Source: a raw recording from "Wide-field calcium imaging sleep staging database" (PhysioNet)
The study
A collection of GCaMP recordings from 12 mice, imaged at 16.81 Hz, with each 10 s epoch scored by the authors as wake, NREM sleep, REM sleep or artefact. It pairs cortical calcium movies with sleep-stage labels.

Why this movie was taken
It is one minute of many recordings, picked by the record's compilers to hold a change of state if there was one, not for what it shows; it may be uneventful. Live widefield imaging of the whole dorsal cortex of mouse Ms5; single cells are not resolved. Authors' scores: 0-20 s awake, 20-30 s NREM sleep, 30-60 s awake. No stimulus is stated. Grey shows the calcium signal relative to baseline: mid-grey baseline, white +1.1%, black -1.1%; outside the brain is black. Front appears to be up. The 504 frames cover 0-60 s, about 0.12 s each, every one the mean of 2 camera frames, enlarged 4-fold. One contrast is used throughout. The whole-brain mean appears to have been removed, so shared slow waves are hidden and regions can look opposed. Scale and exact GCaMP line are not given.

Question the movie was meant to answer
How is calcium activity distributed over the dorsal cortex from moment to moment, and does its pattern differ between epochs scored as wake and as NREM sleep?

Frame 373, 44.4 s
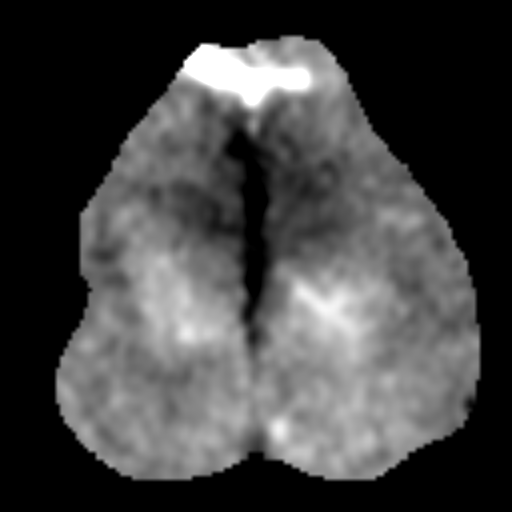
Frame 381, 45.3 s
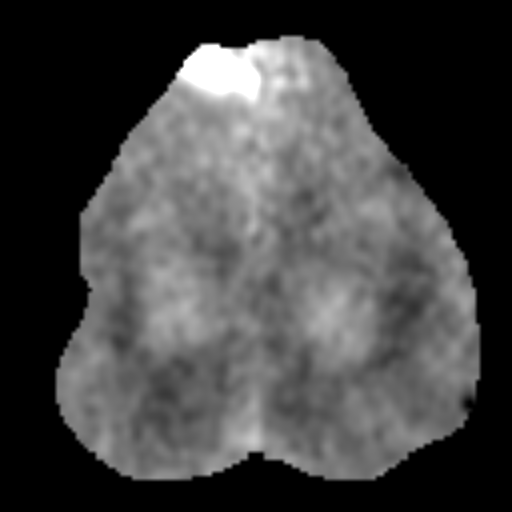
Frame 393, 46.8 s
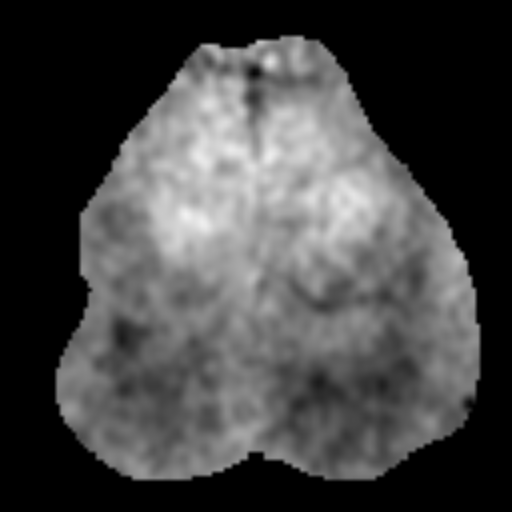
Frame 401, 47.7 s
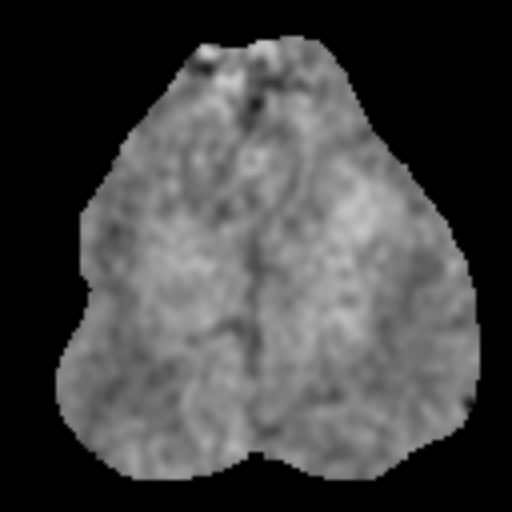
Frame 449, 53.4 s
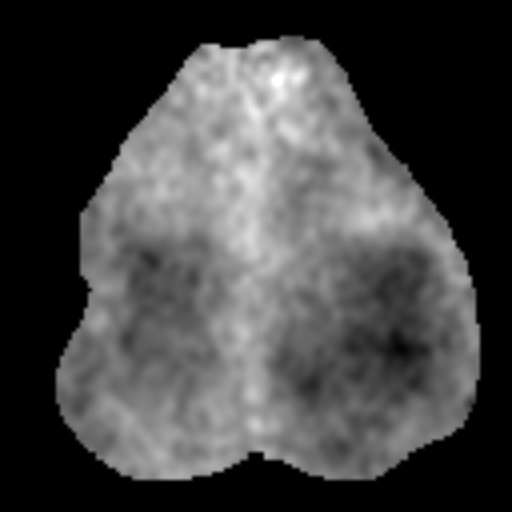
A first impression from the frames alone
Recurring, left-dominant paired medial somatosensory/parietal bursts in awake-scored time. Seen: these areas rise from near baseline to about 1% within 0.2-0.3 s at 43.5, 47.1 and 56.2 s, with a small echo at 52.1 s. Each time lateral motor areas are or become relatively low. Nothing comparable is seen in the first 43 s. The events differ: the first lasts over 1 s with strong sinus darkening, whereas the third is brief, left-saturated and peaks while the sinus is lightening. The left peak at 56.3 s lies slightly nearer the midline than at 44.4 s. Established: calcium can rise this fast, while blood volume usually changes more slowly. Inference: this may be an intermittent body-movement or arousal-linked somatosensory/parietal network event, perhaps involving different body parts, rather than one fixed response. Motion may contribute, especially to the first.

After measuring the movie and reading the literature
Brief paired flashes near presumed hindlimb cortex
In the last quarter of a one-minute recording from one awake mouse, two mirror-image patches of cortex, probably areas that feel the hind legs and trunk, brightened together three times for about half a second to one and a half seconds each, possibly because the mouse moved, which could not be checked.

The tests that would identify the cause, body video or EMG, a calcium-independent channel and a shifted baseline image, cannot be run on these files. What follows separates what is seen from what is guessed.

Seen: three of the four named events are clear. Two compact patches beside the midline brighten at 43.5, 47.0 and 56.1 s; the 52.0 s echo is weak. Event 1 rises in one 0.12 s frame and has a second peak at 44.4 s. Event 3 ramps on the left for half a second. The change maps resemble one another (0.89-0.93), and at these positions nothing similar happens in the first 43 s.

That comparison is partly circular, because the positions came from the events. With position free and the hemispheres shifted in time as a null, only events 1 and 3 stand out (p<0.002 and 0.016). Event 2 (p=0.12) is matched by paired transients elsewhere at 23.5 and 25.4 s. Paired transients beyond chance also occur in all three other Ms5 movies, in wake, REM and NREM. Only one, fc10 at 3.2 s in NREM-scored time, lies at the same place. In Ms1 one of two movies passes and the other is borderline; those are unregistered and more one-sided. Restriction to wake is therefore not supported.

The left patch is modestly stronger, equal to the right in the later phase of event 1, and clipped by the display in places. The raw shift of its peak is real but falls to about one pixel after subtracting the preceding image. Frame averaging and enlargement cannot make such events; averaging two camera frames slightly blurs onset. Whole-brain mean removal exaggerates the motor-area decrease. The minute was excerpted for a change of state, so event rate and clustering cannot be generalised.

Motion is not excluded. Both rims darken, sinus edges change in event 2 and fine texture grows up to 1.23-fold in events 2 and 3; a smooth field explains half of event 1. Against motion as the main cause, the patches are compact and of one sign, and texture is unchanged at event 1 onset.

Inferred: the likeliest cause is hind-leg or trunk movement (about 60%). Amplitude and region fit published work (PMC5648115; PMC7332290). The sinus does not behave consistently: it darkens in two events and the echo but lightens in event 3, and the published venous HbT fall would predict brightening (PMC11931294). Spontaneous motifs without movement are the main rival (PMC7026117), and that opened paper is also the closest known result. What remains as new is only another example, in one mouse. The source paper was not found.

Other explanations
1) Spontaneous bilateral cortical motif without movement (PMC7026117), about 25%. For: paired transients in 4 of 5 other movies beyond the time-shift null and in several states. Against: clustering in 13 s with sinus changes, weak evidence.
2) Motion or illumination artefact as main cause, about 10%. For: a quadratic field explains 54% of the event 1 map, 62% with vessel maps and their derivatives; both rims darken, right -2.6 and left -0.7 sd in event 1, right -3.8 and left -2.3 in event 3; sinus edge asymmetry z -1.7, -2.5, 0.2 in events 1-3; fine-scale energy rises 1.05-1.23 x in events 2 and 3. Against: two compact same-sign patches; fine-scale energy 1.01-1.02 x at event 1 onset; rims do not oppose each other as a sideways shift would give. The decisive test, shifting a baseline image, cannot be run.
3) Haemodynamic or absorption residue, about 5%. Against: speed. The second phase of event 1, with strong sinus darkening, may contain some.
4) Whole-brain mean removal exaggerates the opposing motor decrease and can shift amplitudes; it cannot by itself make two local patches. A partial contributor, counted in none of the above.

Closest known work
Nearest: PMC7026117 (opened in passages): spontaneous bilateral hindlimb, forelimb and whisker motifs in mouse cortex. Same: brief, spontaneous, bilateral, limb areas. Differs: voltage dye, stimulus-derived templates, mainly anaesthetised with a quiet-wake subset. Left as new: nothing of kind, only GCaMP examples in one mouse.
PMC7332290 (opened in passages): hindlimb movement covaries with hindlimb-cortex GCaMP; differs by having video and a licking task.
PMC5648115 (opened in passages): Culver laboratory, global signal regression, hindpaw response about 0.6%; evoked and connectivity averages, not single events.
PMC10120783 (opened in passages): spontaneous locomotion start gives widespread increases, S1 nodes largest in steady walk; averaged treadmill data.
PMC11931294 (opened in passages): early venous HbT decrease at locomotion; no calcium.
PMC7179949 (opened in passages): paw position decoded from S1 signals; task.
PMC6814845, PMC5328594: abstracts only, not opened.

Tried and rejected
- Whole-map template correlation across movies: stays at 0.6-0.75 during fc6's sustained posterior brightening, so unspecific.
- Fixed-position detector as a test of rarity: circular, positions came from the events; replaced by free position with a time-shift null, which weakened event 2 and the echo.
- Regression on smooth field and vessel-map derivatives as a motion test: indecisive.
- Consistent shift toward the midline between events: about 1 px after baseline subtraction, though real in raw images.
- Atlas registration, baseline-shift motion simulation, calcium-independent control: not possible with these files.

